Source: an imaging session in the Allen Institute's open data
# When a film lets up, visual cortex drops into a 4–5 Hz rhythm

About nine times a minute, the visual cortex of this mouse stopped doing what it had been doing. Thousands of neurons, each busy with its own part of a film, went quiet together, pulsed in unison, and then resumed. A typical interruption lasted two thirds of a second. It cut the activity of the tissue by a third to a half, and it hit hardest the deep cells that otherwise kept going through quiet scenes.

These interruptions were not random. They tended to begin when the film's drive on the cortex fell away and to end when it picked up, and they could vanish for minutes, apparently with a change of internal state. Between them the circuit was strikingly faithful: all 2,674 neurons studied followed the film.

## The circuit and the experiment

Primary visual cortex receives the eye's signals through the thalamus. Thalamic axons end most densely in layer 4, which excites layers 2 and 3 above it. These in turn excite layer 5, a main source of output to the rest of the brain. Deep cortical cells also project back to the thalamus, so the two structures form a loop that can either relay signals or oscillate.

The mouse, a 16-week-old male, carried a sensitive calcium indicator, jGCaMP8s, expressed broadly in neurons and tethered to ribosomes to concentrate it in cell bodies. Excitatory and inhibitory cells cannot be told apart here. A two-photon microscope followed eight stacked planes, each 400 µm wide, from 50 to 400 µm deep. Judging by cell size and packing, the top plane lay at the lower edge of layer 1, the small crowded cells near 250 µm were in layer 4, and the large cells at 350–400 µm were in upper layer 5. These assignments are estimates.

Each cell was sampled 9.5 times a second. Because pairs of planes were visited in turn, the column as a whole was sampled 38 times a second, fast enough to reveal a rhythm that a single plane would blur. "Activity" below is inferred from calcium and is not a count of spikes.

The mouse, head-fixed on a running disc, watched films for 76 minutes, with no task. Fifty-five films were each shown once. In the middle of the session, one 81-second film ran 20 times in a row. Frame times agreed with a light sensor on the screen to within a millisecond, and a switch of film roughly doubled cortical activity within about 0.2 s. Neither the pictures nor any record of running or of the eyes was available, so what follows about scenes and arousal is read from the neurons themselves.

## The whole column pulses in short bouts

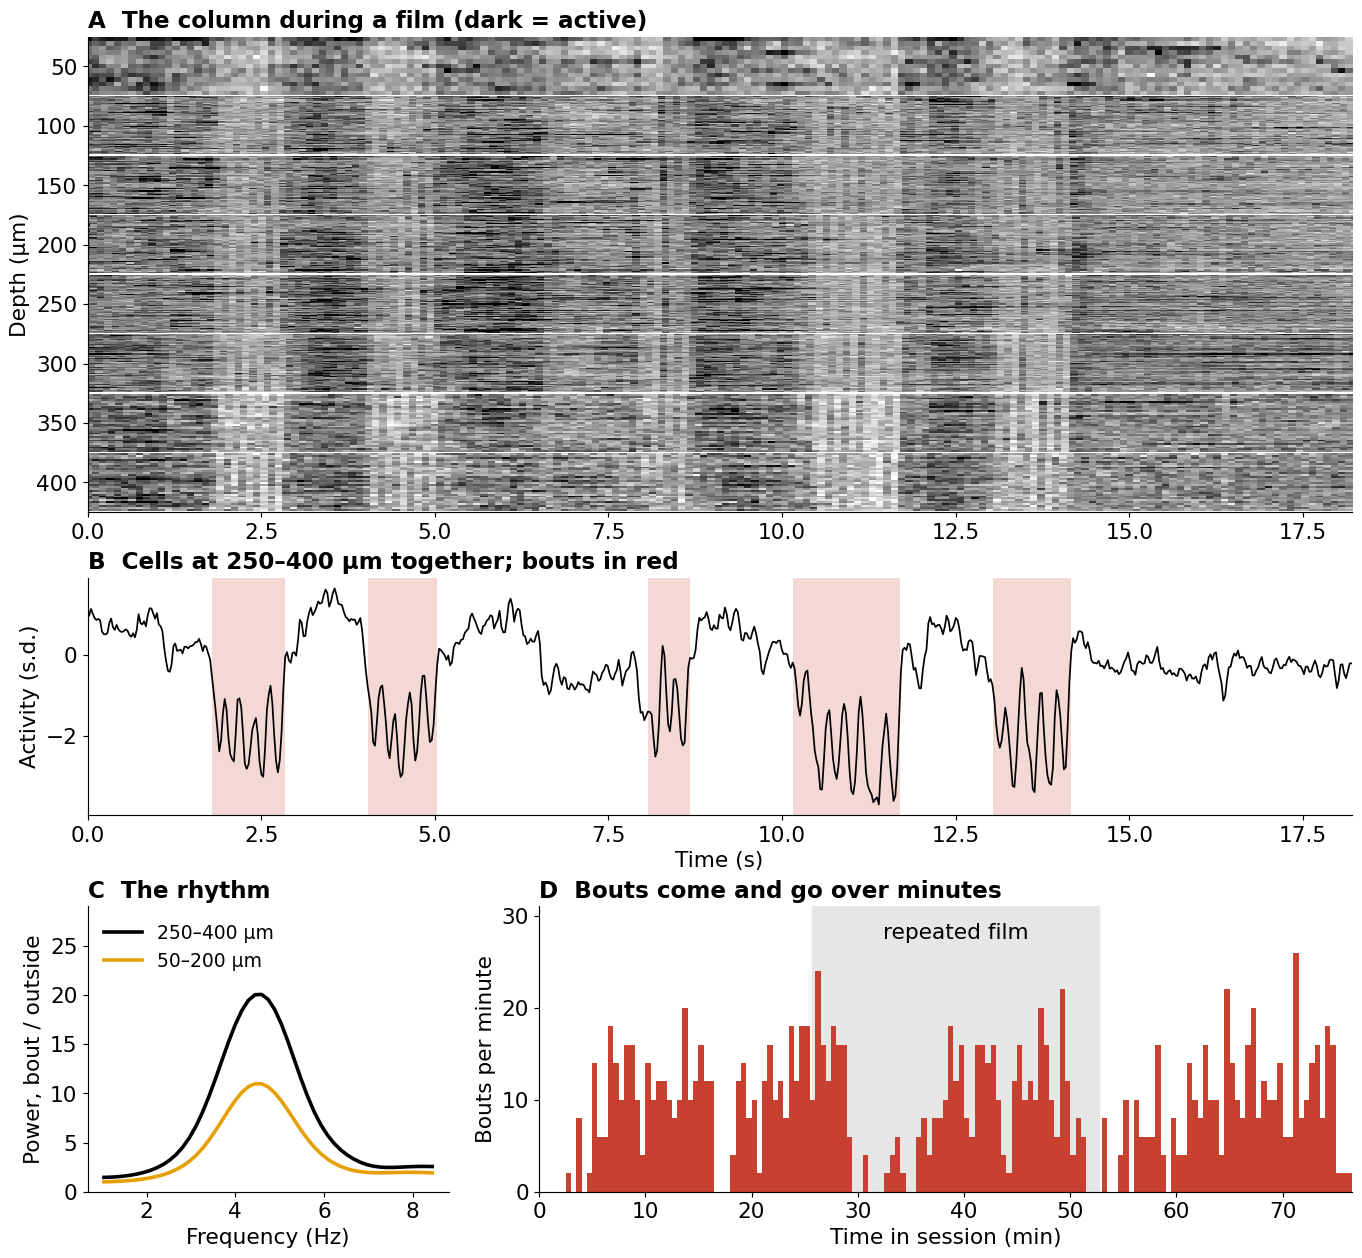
Panels A and B show an especially clear 18-second stretch, with each row of A averaging eight cells. Activity sinks at every depth, oscillates at a low level, and recovers abruptly. Call it a bout when the deeper cells pass through at least two pronounced troughs less than 0.4 s apart. The session held 688 bouts, with a median length of 0.67 s and a maximum of 2.7 s. Nearly 40% had only two troughs. Bouts filled 11.5% of the time, or 9–13% under stricter and looser definitions. Comparable runs of upward peaks were roughly a tenth as common or rarer, so this is a rhythm of pauses.

The troughs came about 0.21 s apart. During longer bouts, power near 4.5 Hz rose twentyfold in the deeper half of the column. It rose elevenfold in the upper half, whose cells played no part in defining the bouts. The signals of 93% of neurons were locked to the cycle, and none of those peaked in opposition to the rest. With the surrounding glow subtracted in full, 80% remained locked.

Movement of the brain is a poor explanation. A shift of focus brightens some cells and dims others, whereas bouts dimmed 97% of cells. In 87%, the cell body dimmed more than the tissue around it, which argues against background glow as the source. Flicker in the film does not explain the rhythm either: on showings nearly free of bouts, the same scenes produced little of it.

Electrode studies describe a close match. A 3–6 Hz oscillation is the most prominent pattern in the visual cortex of awake, immobile mice. It contains silences of 50–150 ms, engages both excitatory and inhibitory cells, and has been proposed as the counterpart of the human alpha rhythm (Senzai and colleagues, 2019, Neuron). Other work ties it to the loop between thalamus and cortex (Nestvogel and McCormick, 2022, Neuron). The bouts are very probably that rhythm, seen here cell by cell during continuous viewing.

## Bouts tend to start as drive falls and end as it rises

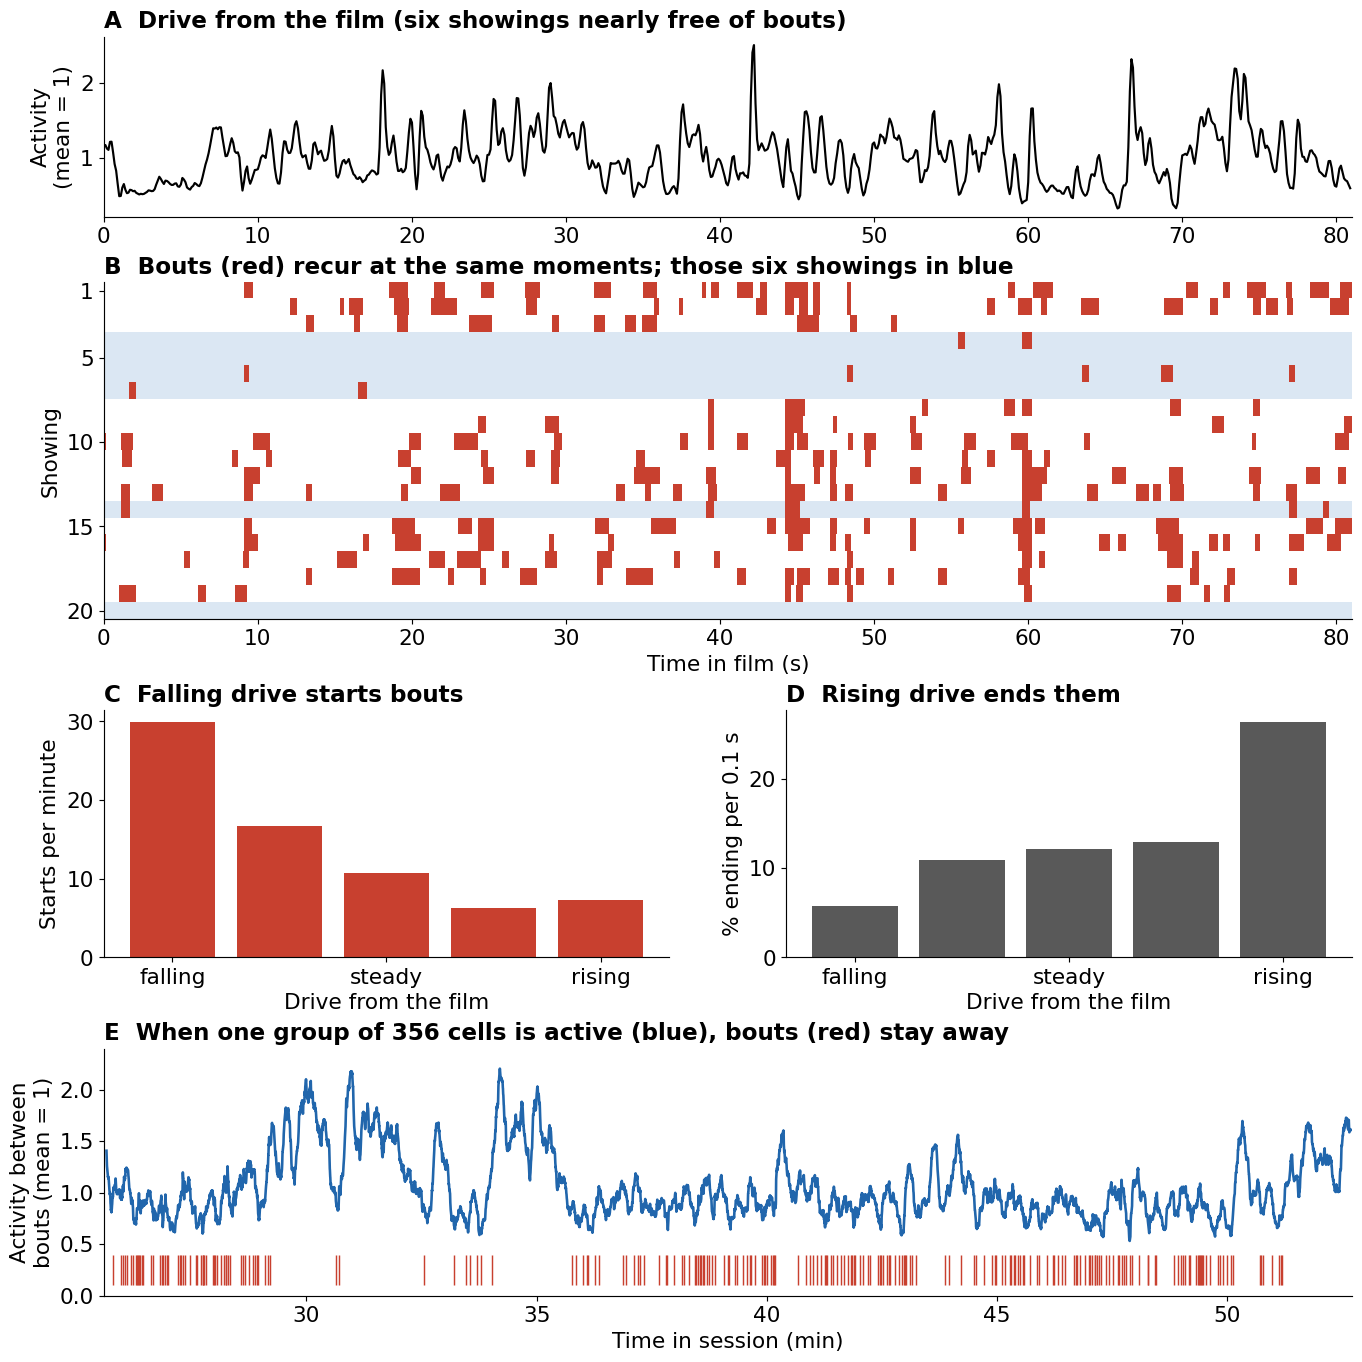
Six showings of the repeated film were nearly free of bouts, which took up about 2% of their time. The population's response on those showings gives a separate measure of how hard each moment of the film drives the cortex. On the other 14 showings, bouts took up 14% of the time and kept returning to the same places. One moment carried a bout on 12 of the 14 showings and another on 11. With the timing shuffled, even the most favoured moment rarely exceeded 8.

Much depended on the direction of change. In the fifth of the film where drive was falling most steeply, bouts began 30 times per minute. Where it was rising most steeply, they began 7 times per minute (p < 0.002). The recent past mattered even when present drive was low: a quiet moment set off 27 bouts per minute if the preceding second or so had been strong, and 13 if it had been weak. Low drive could make troughs easier to detect, but bouts recognised by their rhythm alone showed the same bias, at about twofold.

Rising drive did the opposite. An ongoing bout had a 26% chance of ending in the next tenth of a second when drive was climbing, against 6% when it was falling. The films shown only once hinted at the same. In the second after a switch of film, bouts occupied 8% of the time instead of the expected 13% (55 switches, p = 0.05).

Simple cortical fatigue does not fit well. If it were the cause, a bout should follow an unusually strong response to a scene. In fact, activity about a second before a bout was 7% lower than on showings where the same scene passed without one.

In electrode recordings, visual stimulation blocks the rhythm and the end of a stimulus often releases it (Senzai and colleagues, 2019). This session suggests that the ordinary ebb and flow within a film is enough to work the same switch, although blinks or eye movements prompted by the film could contribute. A plausible mechanism is that excitation withdraws faster than inhibition, leaving thalamic cells hyperpolarised. Such cells are known to fire rebound bursts, which could pace the cortex until fresh input depolarises them. The thalamus was not recorded, so this remains a hypothesis.

## A slower state decides whether bouts can happen

The same scene could trigger a bout on one showing and nothing a few minutes later. Seventeen bout-free spells longer than 30 s added up to 20 minutes, where randomly timed bouts would have left about 2.5 minutes. The longest, nearly three minutes, opened the session.

A minority of neurons marked these spells. During the films shown once, 356 cells (13%) were at least 1.5 times as active in bout-free spells as in the gaps between bouts at other times. They occurred at all depths but were scarcest at 250–300 µm. Another 159 cells (6%) had the opposite preference.

The preference carried over to the repeated film, which had no part in choosing the cells. There, 85% of the first group were again more active on the nearly bout-free showings, by a median factor of 1.35. Their transients grew while their baseline stayed put, which argues against a change of focus. They also forecast the rhythm (panel E). When their activity was in its top quarter, bouts in the next five seconds came at 3 per minute, against 12 when it was in its bottom quarter. The column's average activity, dominated by the film, was a poor guide. Measured against its usual level for each scene, however, it too forecast bouts, at 4 against 11 per minute.

Arousal or running is the obvious guess for this state, since movement abolished the rhythm in the recordings of Senzai and colleagues. Reports differ, however: Einstein and colleagues (2017, Journal of Neuroscience) found a 3–5 Hz oscillation about equally often at high and low arousal. The marker cells may simply receive the same modulatory input that steadies the thalamus. Nothing here shows that they suppress bouts themselves.

## Deep cells ride out quiet scenes but not bouts

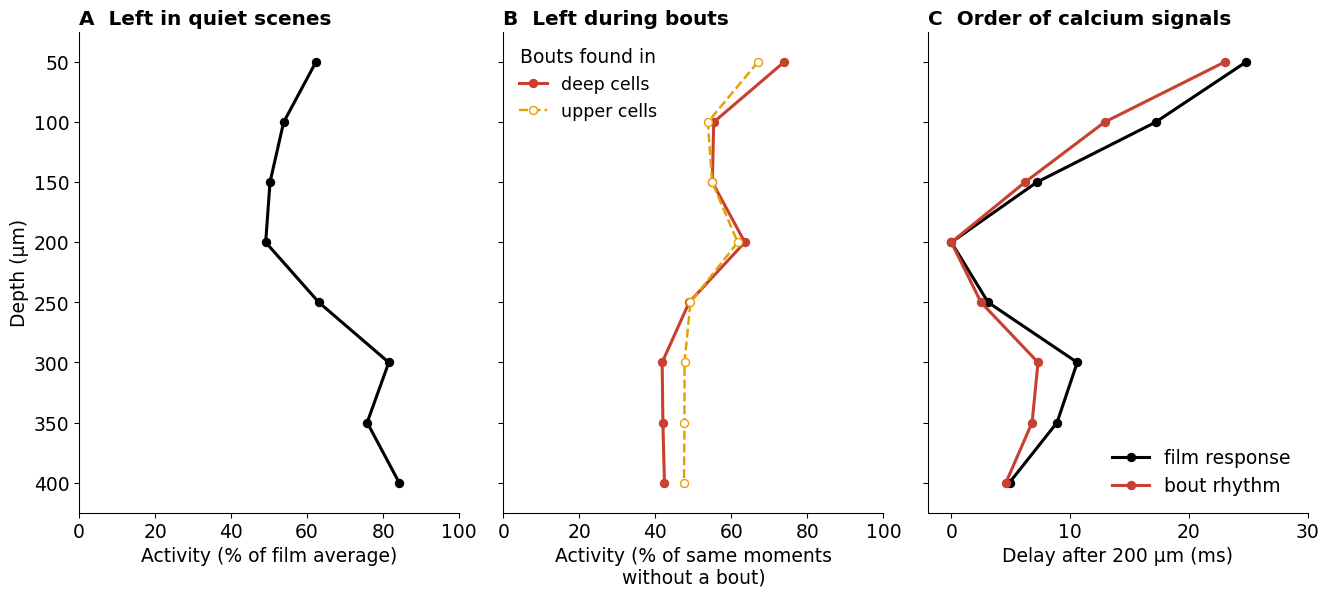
A quiet scene and a bout both lower activity at every depth, but they weigh differently on the deep cells. In the quietest 15% of the film, outside bouts, cells at 100–200 µm fell to 49–54% of their average activity. Cells at 300–400 µm kept 76–84%. The gap narrowed to about ten points when the deep cells alone defined which scenes were quiet. The upper cells depended more on what the film offered, while the deep cells sustained a steadier background.

Bouts reversed this pattern. Compared with the same film moments without a bout, cells at 100–200 µm kept 55–64% of their activity and cells at 300–400 µm only about 40%. The column as a whole kept 50%. Because bouts were defined by low activity in the deeper cells, these figures may overstate the loss. When the upper cells defined the bouts instead, the deep cells kept 48%, still less than those above (panel B). Bouts recognised by rhythm alone cut the total to 64%, again most strongly at depth.

Few cells escaped. Clear suppression appeared in 78% of all neurons and in about 96% of those at 300–400 µm. Only 21 neurons became clearly more active, and just 12 of them did so during the other films as well. If local inhibitory cells enforce the pauses by firing throughout a bout, they are very rare in this sample or poorly reported by the indicator.

The column then overshot. In the first 0.3 s after a bout, activity was 27% above its usual level for that scene, and about a second later it was still 9% above. The first figure is probably inflated, since recovery is what marks a bout's end.

Layer 5 cells are known to fire at higher sustained rates than cells in layers 2 and 3 (Senzai and colleagues, 2019). One reading is that their background depends on continuous thalamic and recurrent excitation, which survives a quiet scene but collapses in each pause. If so, targets of the deep layers would register a bout quite differently from a lull in the film.

## The rhythm passes through the layers in the same order as vision

Outside bouts, fast responses to the film appeared first at 200–250 µm (panel C above). Cells at 150 µm followed those at 200 µm by about 7 ms, those at 100 µm by 17 ms, and those at 50 µm by 25 ms. Below, cells at 300–350 µm lagged by about 10 ms and those at 400 µm by 5 ms. Each delay is uncertain by several milliseconds, and slower parts of the response lagged more. The early middle and late surface were the most consistent features.

The pulses within bouts followed nearly the same profile (correlation 0.99 across the eight depths). They came first at 200 µm, 13 ms later at 100 µm and 23 ms later at 50 µm. They lagged by 7 ms at 300–350 µm and by 5 ms at 400 µm. Sideways, along the one axis that could be timed cleanly, they were simultaneous to within 3 ms over 400 µm.

An early zone in the middle of the column, with a hint of a second one deeper, fits the known thalamic inputs to layer 4 and to the deep layers. Electrodes likewise find that layer 4 and lower layer 5 fire first in each cycle (Senzai and colleagues, 2019). The rhythm may therefore enter by the same route as visual signals. These are delays between averaged calcium signals, however, and differences in calcium handling between depths would impose a shared order on any fast signal. The order of scanning cannot produce the whole pattern, because the top and bottom planes were imaged at the same instant and still differed by 18–20 ms.

## No neuron ignored the film, and bouts did not erase it

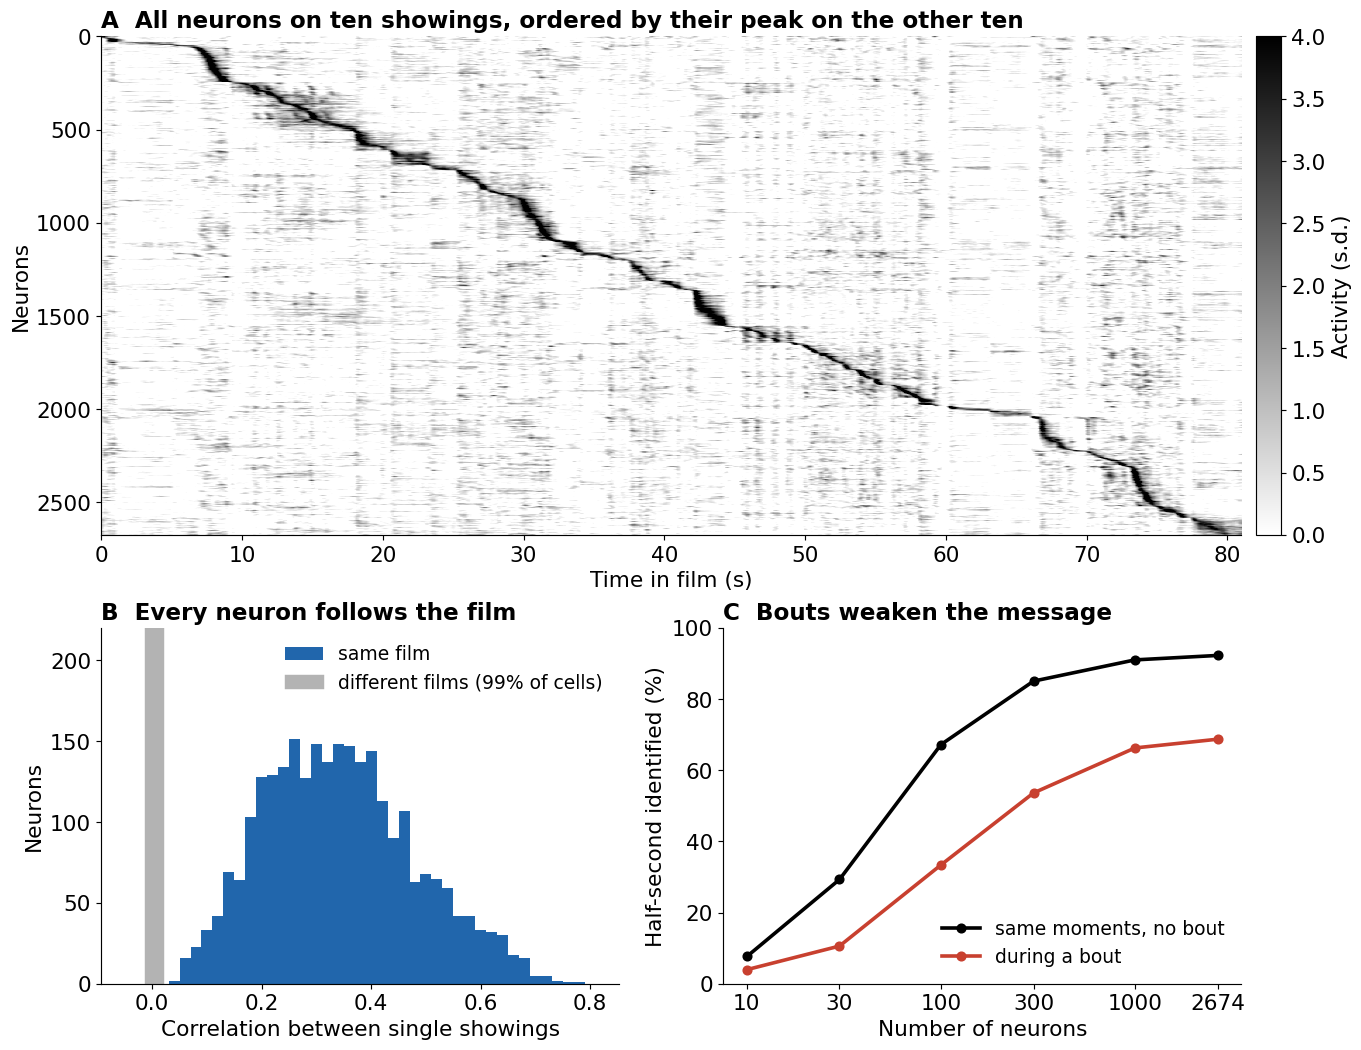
Every one of the 2,674 neurons repeated its response to the film more closely than chance (p < 0.01 for each). The same test on stretches of different films passed 0.9% of cells, as it should. All cells still passed after discounting the glow around them, their five nearest neighbours and the average of their plane. Even 30 seconds of film and ten showings were enough for 97–99% of them. Wholly silent neurons may have escaped detection.

Significant does not mean dependable. The median correlation between two single showings was 0.33, rising from 0.24 at the top of the column to 0.36–0.38 at the bottom. Only 2% of cells fell below 0.1. A typical neuron put 44% of its activity into its best tenth of the film, with a main peak about half a second wide. Neighbours had little more in common than distant cells: response profiles correlated at 0.06 for cells 20–50 µm apart and 0.05 beyond 300 µm.

In an earlier Allen Institute imaging survey, which included films of 30 and 120 seconds, the largest class of neurons responded reliably to none of the stimuli. That class was empty in electrode recordings, a difference attributed largely to electrodes missing quiet cells (Siegle and colleagues, 2021, eLife). The survey required a clear response on at least a quarter of trials, whereas the test here accepts any repeatable trace of the film. The results need not conflict: a neuron can respond unreliably and still carry a visual signal.

Together the cells were precise. Their pattern on one showing identified the correct half-second of film, out of 162, on 91% of occasions. During bouts this fell to 69%, against 92% for the same moments without a bout, and to about 60% for half-seconds wholly inside one. For a random set of 100 neurons it fell from 67% to 33%. Responses at each cell's favourite moments shrank to a third of their usual size.

Bouts therefore turn the visual signal down while leaving it recognisable, in line with the reduced responsiveness reported by Einstein and colleagues. Visual input probably still gets through in the active part of each cycle. A downstream neuron that samples few cortical cells would lose much more than one that pools thousands.

## Twenty showings changed little

Repetition did not wear down the column's overall response. Allowing for state, activity between bouts changed by about +3% from the first showing to the last, with a standard error of 4%. Cells at 100–200 µm lost about a tenth of their activity, while deeper cells held steady or gained slightly. That could be mild adaptation, but the upper planes also drifted furthest in focus, by 8–10 µm over the session.

The timing of each cell's responses depended more on state than on elapsed time. Response patterns correlated at 0.35 between consecutive showings and 0.33 between showings 10 to 15 apart, no clear decline. They correlated at 0.36 between showings in the same state and 0.32 across states, even with the bouts themselves set aside. The overall activity of individual cells did wander, through either biology or focus. Counting that, the correlation between distant showings fell to 0.31 (p < 0.01), a change about as large as that between states.

The bout-free state was not a better code. It identified the film's moments 92% of the time, against 94% between bouts in the other state.

Stimuli made familiar over four days can come to evoke 5 Hz oscillations in this area (Gao and colleagues, 2021, Journal of Neuroscience), so the repeated film might have been expected to breed bouts. It did not. They came at 9.0 per minute before it, 8.8 during it and 9.2 afterwards, and were already abundant on its first showing of the session. Such learning may need longer than 27 minutes, or may already have happened, since it is not known whether the mouse had seen these films on earlier days.

In this one mouse, then, the cortex's response to a scene owed little to how often it had just been seen. Whether a bout interrupted it depended on the preceding second of input and on a state that shifted over minutes. Whether the animal sees less during a bout is a question this session cannot answer.

